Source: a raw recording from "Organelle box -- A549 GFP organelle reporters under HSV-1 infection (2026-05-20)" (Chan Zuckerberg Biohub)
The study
Live A549 human lung adenocarcinoma cells, each well carrying one of eight GFP-tagged organelle markers, were left uninfected or infected with mCherry-tagged herpes simplex virus 1 (HSV-1) at MOI 3 and imaged every 3 h on a spinning-disk confocal. The collection allows organelles to be compared with and without virus.

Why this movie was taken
It is one of 16 infected fields (well B4) with the VPS35 marker; 9 uninfected fields (well A4) are the control. It was not chosen for what it shows. Top left: GFP-VPS35 (retromer / endosomes), a maximum projection that may not span the whole cell depth. Top right: label-free phase, one plane. Bottom left: viral mCherry, which fills infected cells, one plane. Bottom right: Hoechst (DNA), one plane. Eight frames, at 0, 3, 6, 9, 12, 15, 18 and 21 h after virus was added; 0.349 µm per pixel. Cells can move, divide or detach unseen between frames. Fluorescence is shown with gamma 0.7 and fixed contrast, and the brightest parts can saturate. Bleaching, drift and focus are uncorrected. Fields of one well may overlap and are not independent replicates.

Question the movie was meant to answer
Do the VPS35 signal, cell shape, nuclear DNA stain and viral mCherry change over 21 h after virus is added, and if so when and in which cells?

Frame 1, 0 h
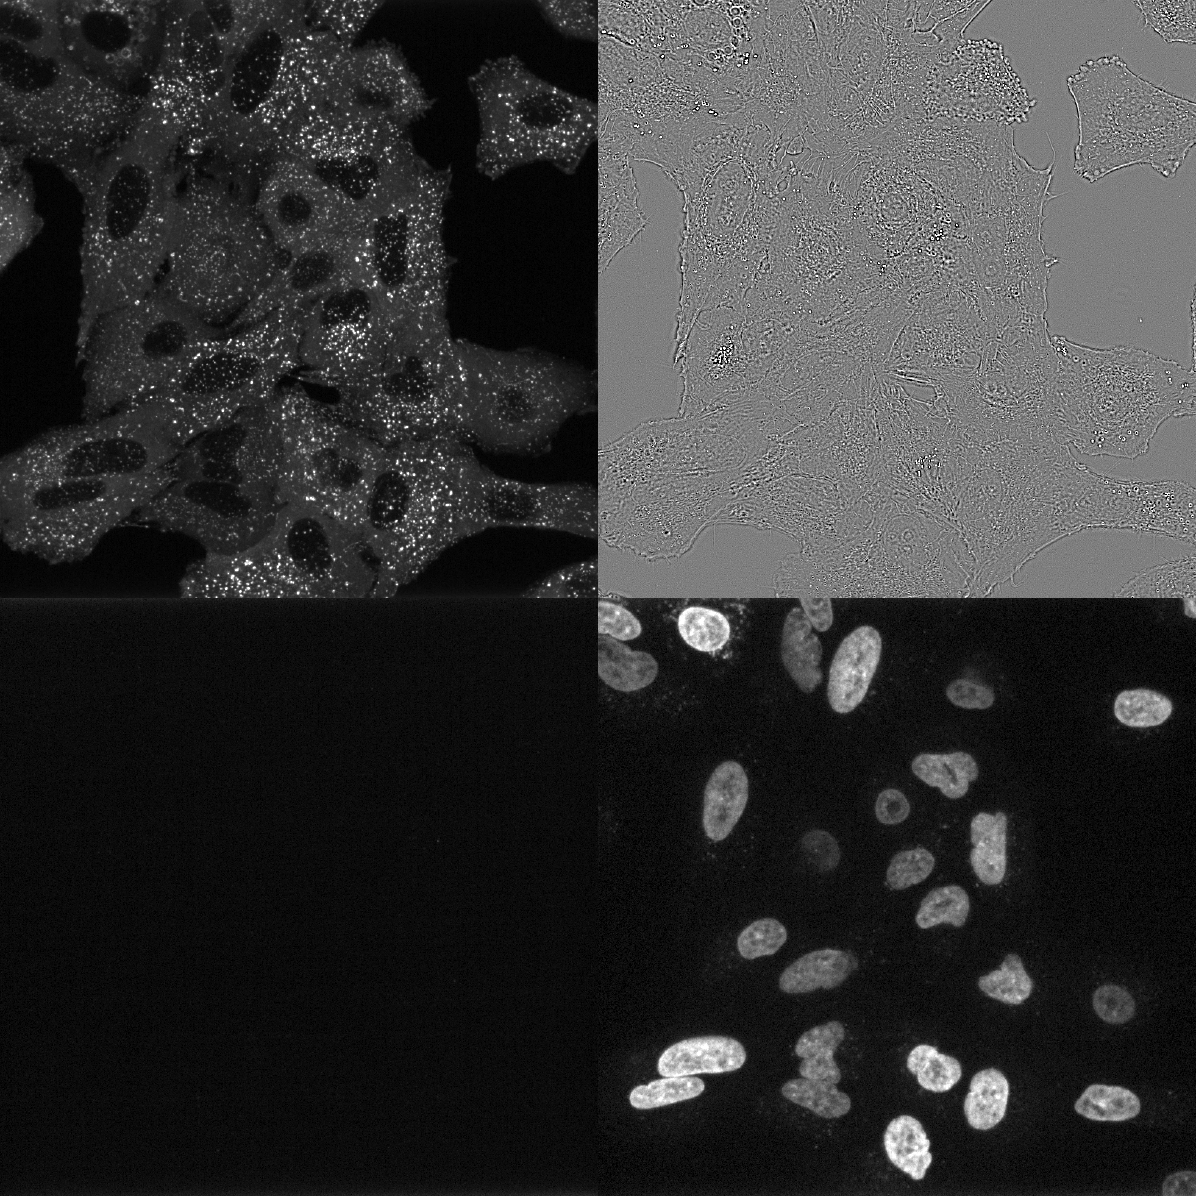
These A549 lung carcinoma cells run their endosomal sorting normally at 0 h, with no sign yet of viral gene expression. VPS35 is the core of retromer, which cycles between the cytosol and endosome membranes, where it helps package receptors and transporters into tubules bound for the Golgi or plasma membrane and so spares them from lysosomes. Both pools are visible: GFP-VPS35 forms many separate puncta, presumably endosomes, over a dimmer cytosolic haze, and is largely excluded from the nuclei. Puncta are scattered through most cells, though some cells hold a denser or brighter set, so each cell is best compared with itself later.

The cells are flat, spread and mostly joined in a patch with free edges. Their nuclei have smooth or lobed outlines and textured chromatin; Hoechst varies between them, partly because one plane cuts them at different heights.

HSV-1 is known to deliver its genome to the nucleus, replicate there, and remodel chromatin, cytoskeleton and membranes. Viral mCherry is at background, as expected before new viral protein accumulates; this cannot tell us which cells virions have entered. The experiment asks whether retromer endosomes reorganise as infection proceeds, and whether that precedes cell rounding or nuclear change.

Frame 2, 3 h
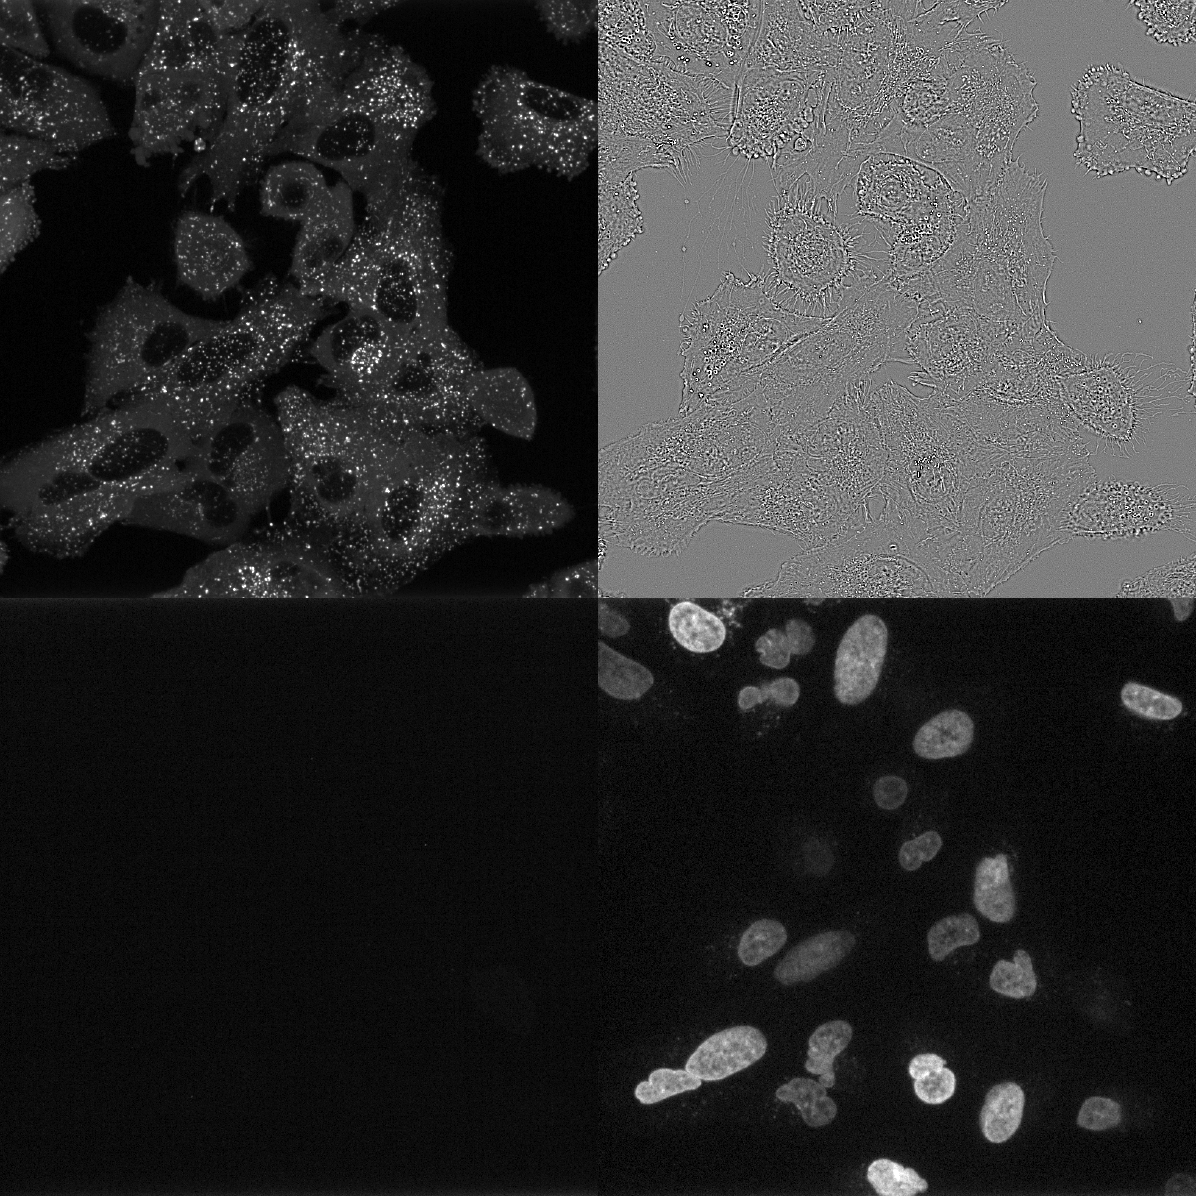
Several cells are pulling in their edges and losing contact with neighbours, so the patch has opened into gaps. The most contracted ones, in the patch centre, at its upper left and on its right margin, leave fine retraction fibres, which suggests that their edges withdrew while some adhesions held. Weakened adhesion or greater actomyosin tension could cause this. Ordinary A549 migration is an unlikely explanation, because uninfected fields hold or gain covered area over the same 3 h while this one falls from about 76% to 68%; a response to handling in the infected well remains possible.

The contracted right-margin cell shows a barely detectable mCherry haze, perhaps the first viral protein, so in nearly every other cell retraction comes before any detectable expression. Its VPS35 puncta are fewer than at 0 h, but they hold at least as large a share of its signal, so retromer is still on endosomes there. Puncta also persist elsewhere, including in the contracted central cell.

Some nuclei look more lobed, perhaps squeezed as cells reshape. The right-margin and central nuclei have faded, probably because contraction lifted them from the Hoechst plane rather than through DNA loss.

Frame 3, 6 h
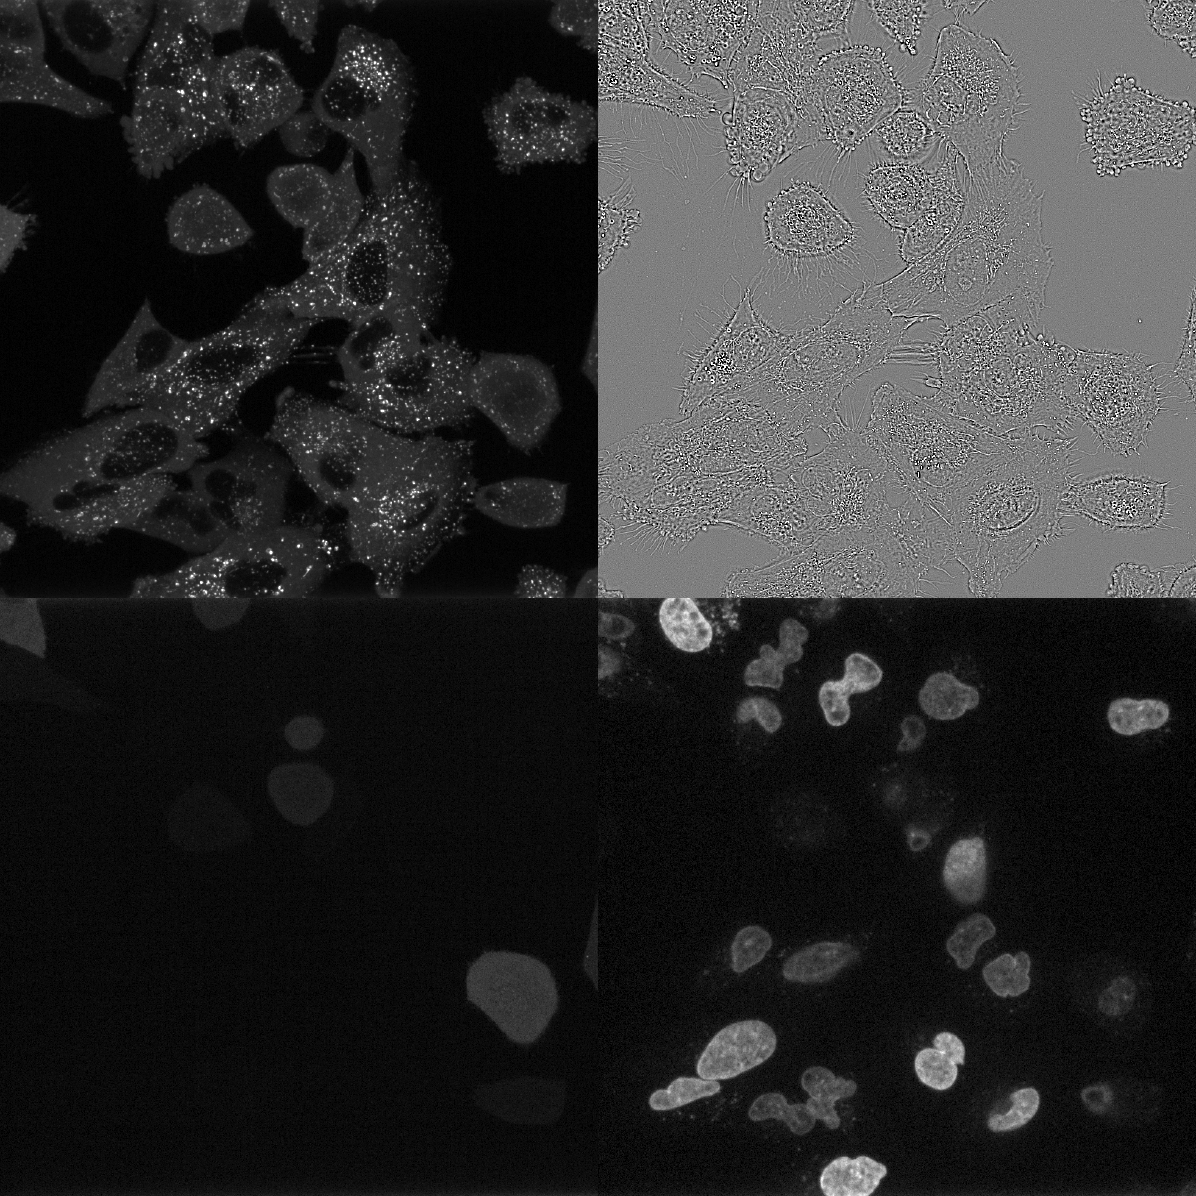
Viral gene expression is now established in a minority of cells and is starting at different times. The right-margin cell, barely detectable at 3 h, now has the strongest mCherry, supporting its earlier haze as early viral expression. Several others have switched on, including two rounded cells in the upper centre; the central contracted cell and lower-right cell are only faintly positive. The spread may reflect viral dose or how fast genomes became active.

The sheet meanwhile keeps breaking up: cells now cover about 57% of the field, and many that have retracted show no mCherry. Contraction therefore runs ahead of detectable viral expression.

VPS35 has lost most of its punctate share in the right-margin and lower-right cells and some in the central cell, while most negative cells keep theirs. Retromer may be leaving endosomes, though thicker cytosol in rounded cells could hide puncta. Contraction alone seems insufficient: the isolated upper-right cell has blebbed, rounded margins yet keeps its puncta and lacks mCherry.

Some positive nuclei look small, dim or rim-stained, perhaps because of early chromatin reorganisation or a shifted focal plane. Lobing also occurs in negative cells, so it does not mark infection.

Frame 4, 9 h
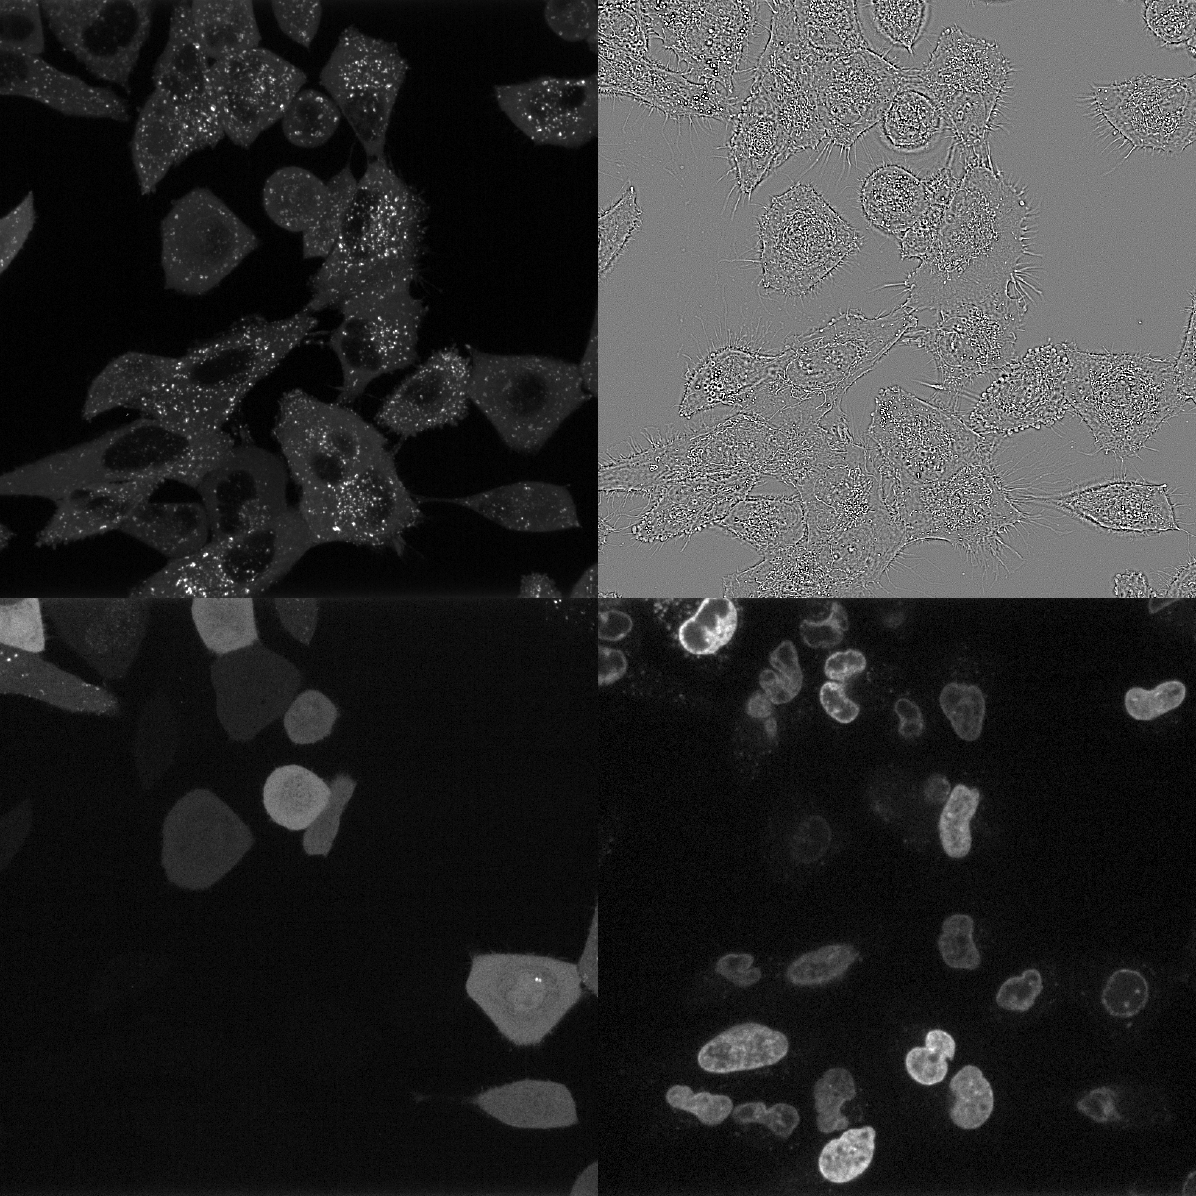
Infection is moving from early expression into nuclear takeover. mCherry has risen strongly in the cells already positive at 6 h, and more cells, mostly in the upper patch, have switched on. Chromatin is now pushed to the rim in several positive nuclei: the right-margin nucleus is a thin Hoechst ring with a few spots, and the bright upper-left nucleus and a two-lobed upper one have lost central texture. The hollow interiors probably hold expanding viral replication compartments, known to displace host chromatin in HSV-1 infection. Most mCherry-negative nuclei stay textured, so focus alone is an unlikely cause.

VPS35 remains mostly diffuse in the central and right-margin cells, but the newly positive upper cell beside the two-lobed nucleus keeps many puncta. Retromer dispersal therefore does not simply accompany early expression; it may come later, or vary between cells.

The central and right-margin cells have re-spread, so their earlier contraction was reversible rather than terminal rounding. Bright mCherry specks in the right-margin nuclear region and an upper-left cell may be viral protein accumulations.

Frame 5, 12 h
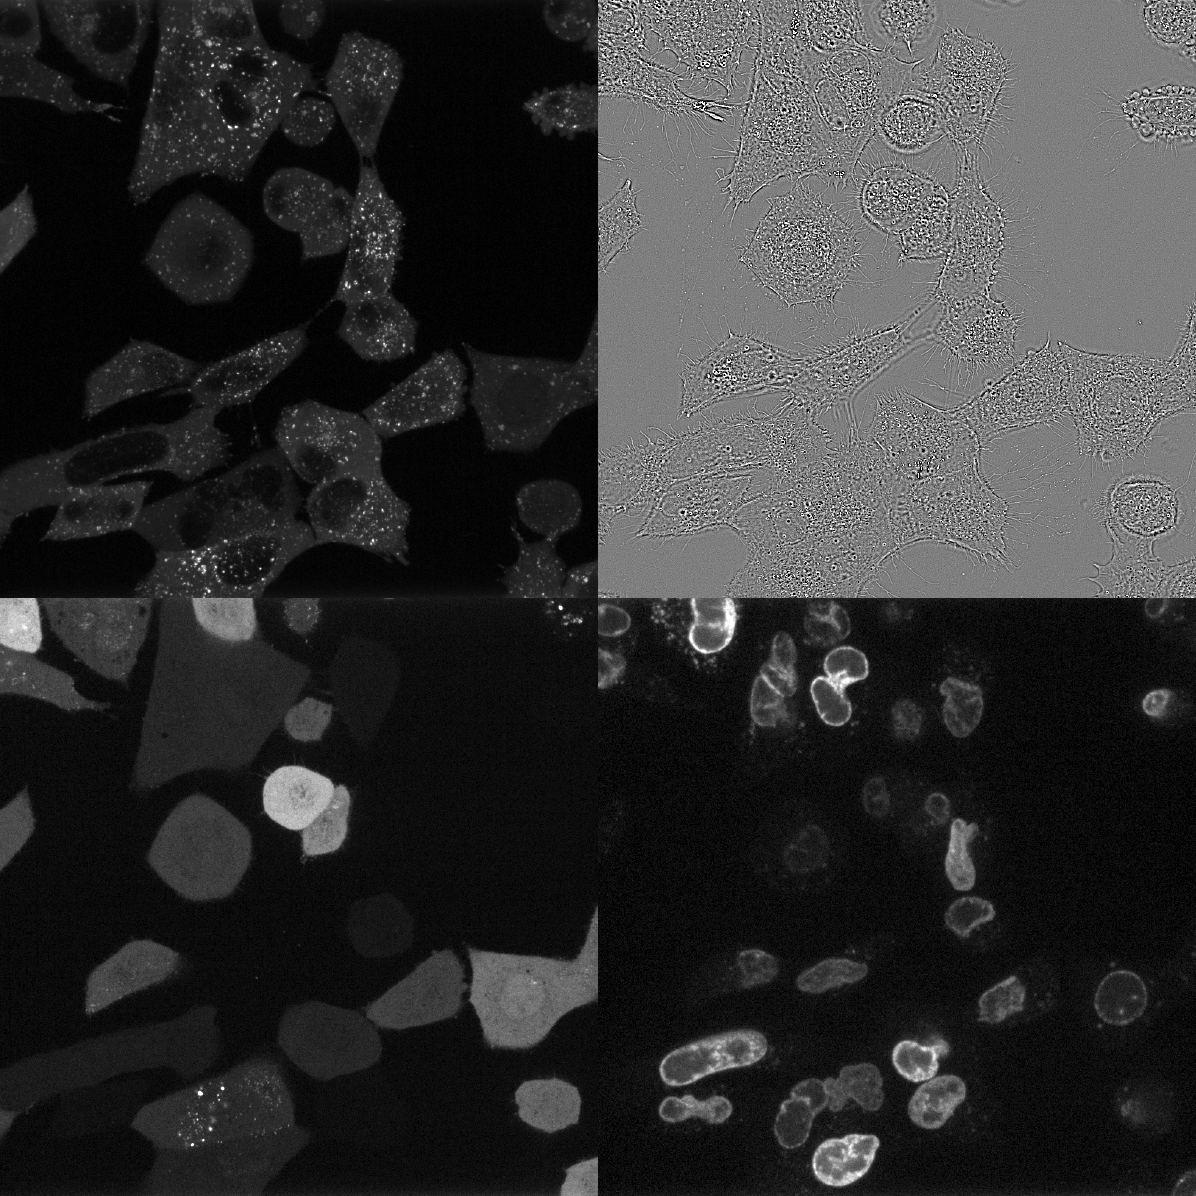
Viral gene expression has now spread through the lower patch, where several cells that lacked mCherry at 9 h have become positive, from faint to moderate. These could be slow starters from the original inoculum or, less certainly at 12 h, cells infected by early progeny. Chromatin is changing even at low mCherry: the elongated lower-left nucleus, evenly textured at 9 h, is now rim-stained with clearings, consistent with replication compartments expanding soon after expression becomes detectable.

In the bottom cell, mCherry has gathered into bright foci that lie within its two Hoechst-stained, VPS35-dark nuclear regions. They are probably viral protein concentrating where viral DNA replicates or capsids assemble, though aggregates would look the same. Of two adjoining upper-left cells, the fainter has caught up with its neighbour, so their shared boundary no longer shows in mCherry; equal brightness alone does not mean fusion.

VPS35 puncta persist in that pair and in several newly positive lower cells, so puncta loss is late or cell-dependent. In the upper-left cell with specked mCherry, VPS35 now also forms a hazy clump beside the nucleus. The positive lower-right cell has rounded up, but the mCherry-negative upper-right cell has also contracted and blebbed, so such stress need not follow detectable expression.

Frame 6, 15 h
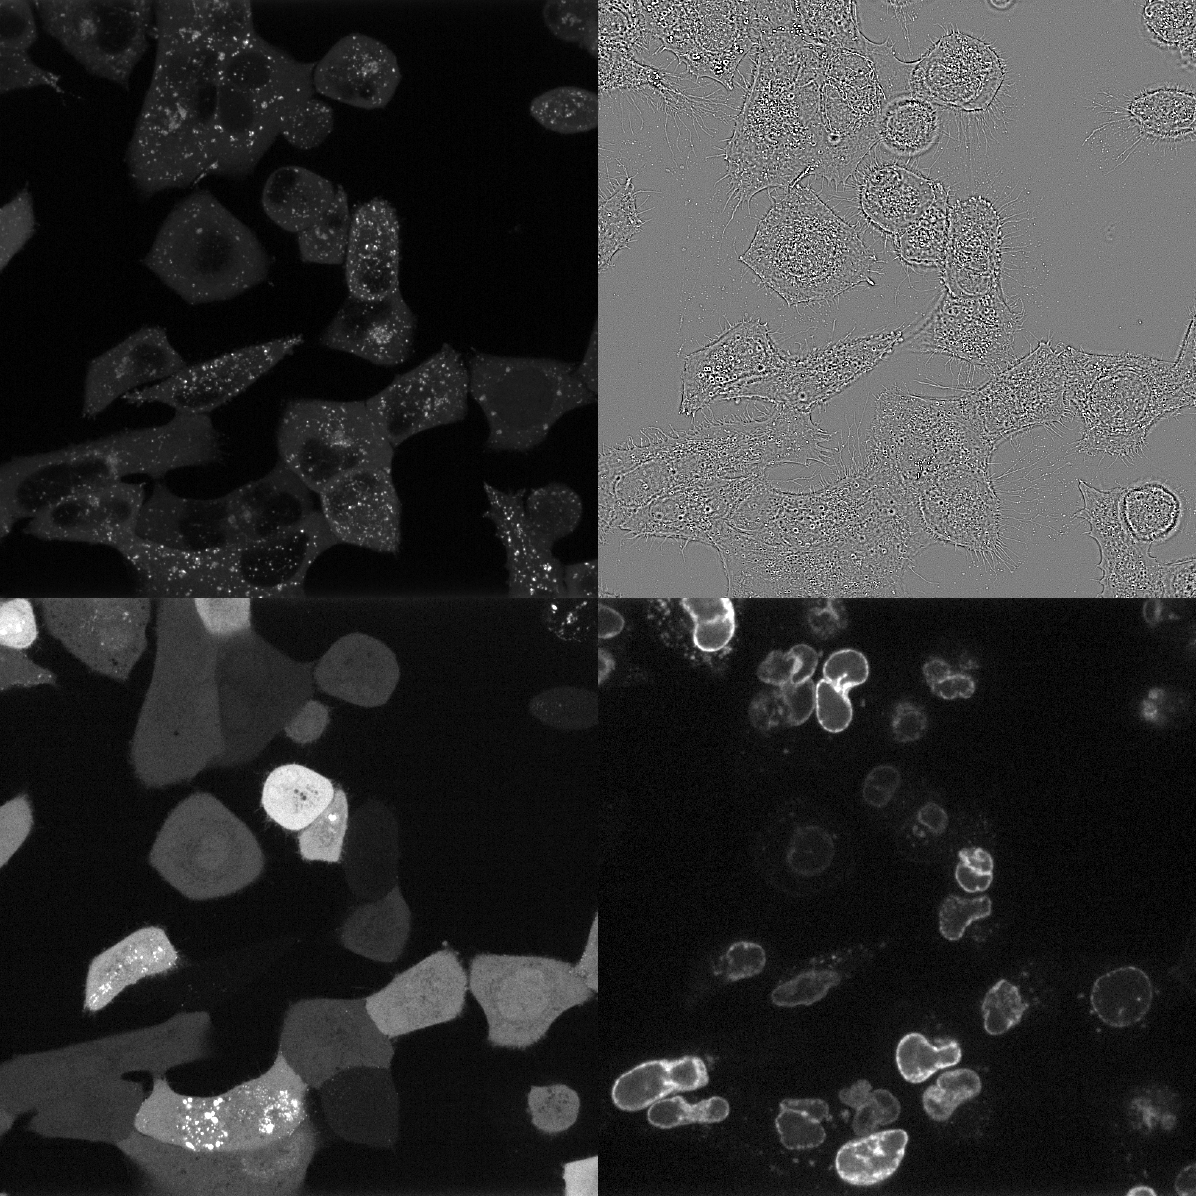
Nearly every cell here is now expressing viral protein, and the cells accumulate it at different rates. Late starters include the middle cell of the column beside the two brightest rounded cells and, faintly, the upper-right cell that blebbed earlier. Its contraction therefore preceded detectable mCherry, though it has since smoothed out. The column cell's elongated, textured nucleus is now compact and rim-stained while mCherry is still faint, again consistent with early replication-compartment growth. In the adjoining upper-left pair, mCherry has nearly doubled in the left cell but barely moved in the right one, giving a sharp border between two separate cells.

In the lower-left and bottom cells, mCherry has risen steeply. The bottom cell's foci are brighter and more numerous and still fill its two nuclei, so they are probably nuclear viral assemblies or aggregates; those of the lower-left cell lie both over the nucleus and in the cytoplasm.

VPS35 is now gathering beside the nucleus in a compact, hazy clump in several positive cells, including the lower-left, bottom and left-pair cells. In infected fibroblasts early endosomes likewise collect around the juxtanuclear membranes as late expression begins (PMC7948757), so retromer endosomes may be joining such a region. Other late-positive cells and the nearly negative spindle cell keep many scattered puncta, so the change is staggered between cells.

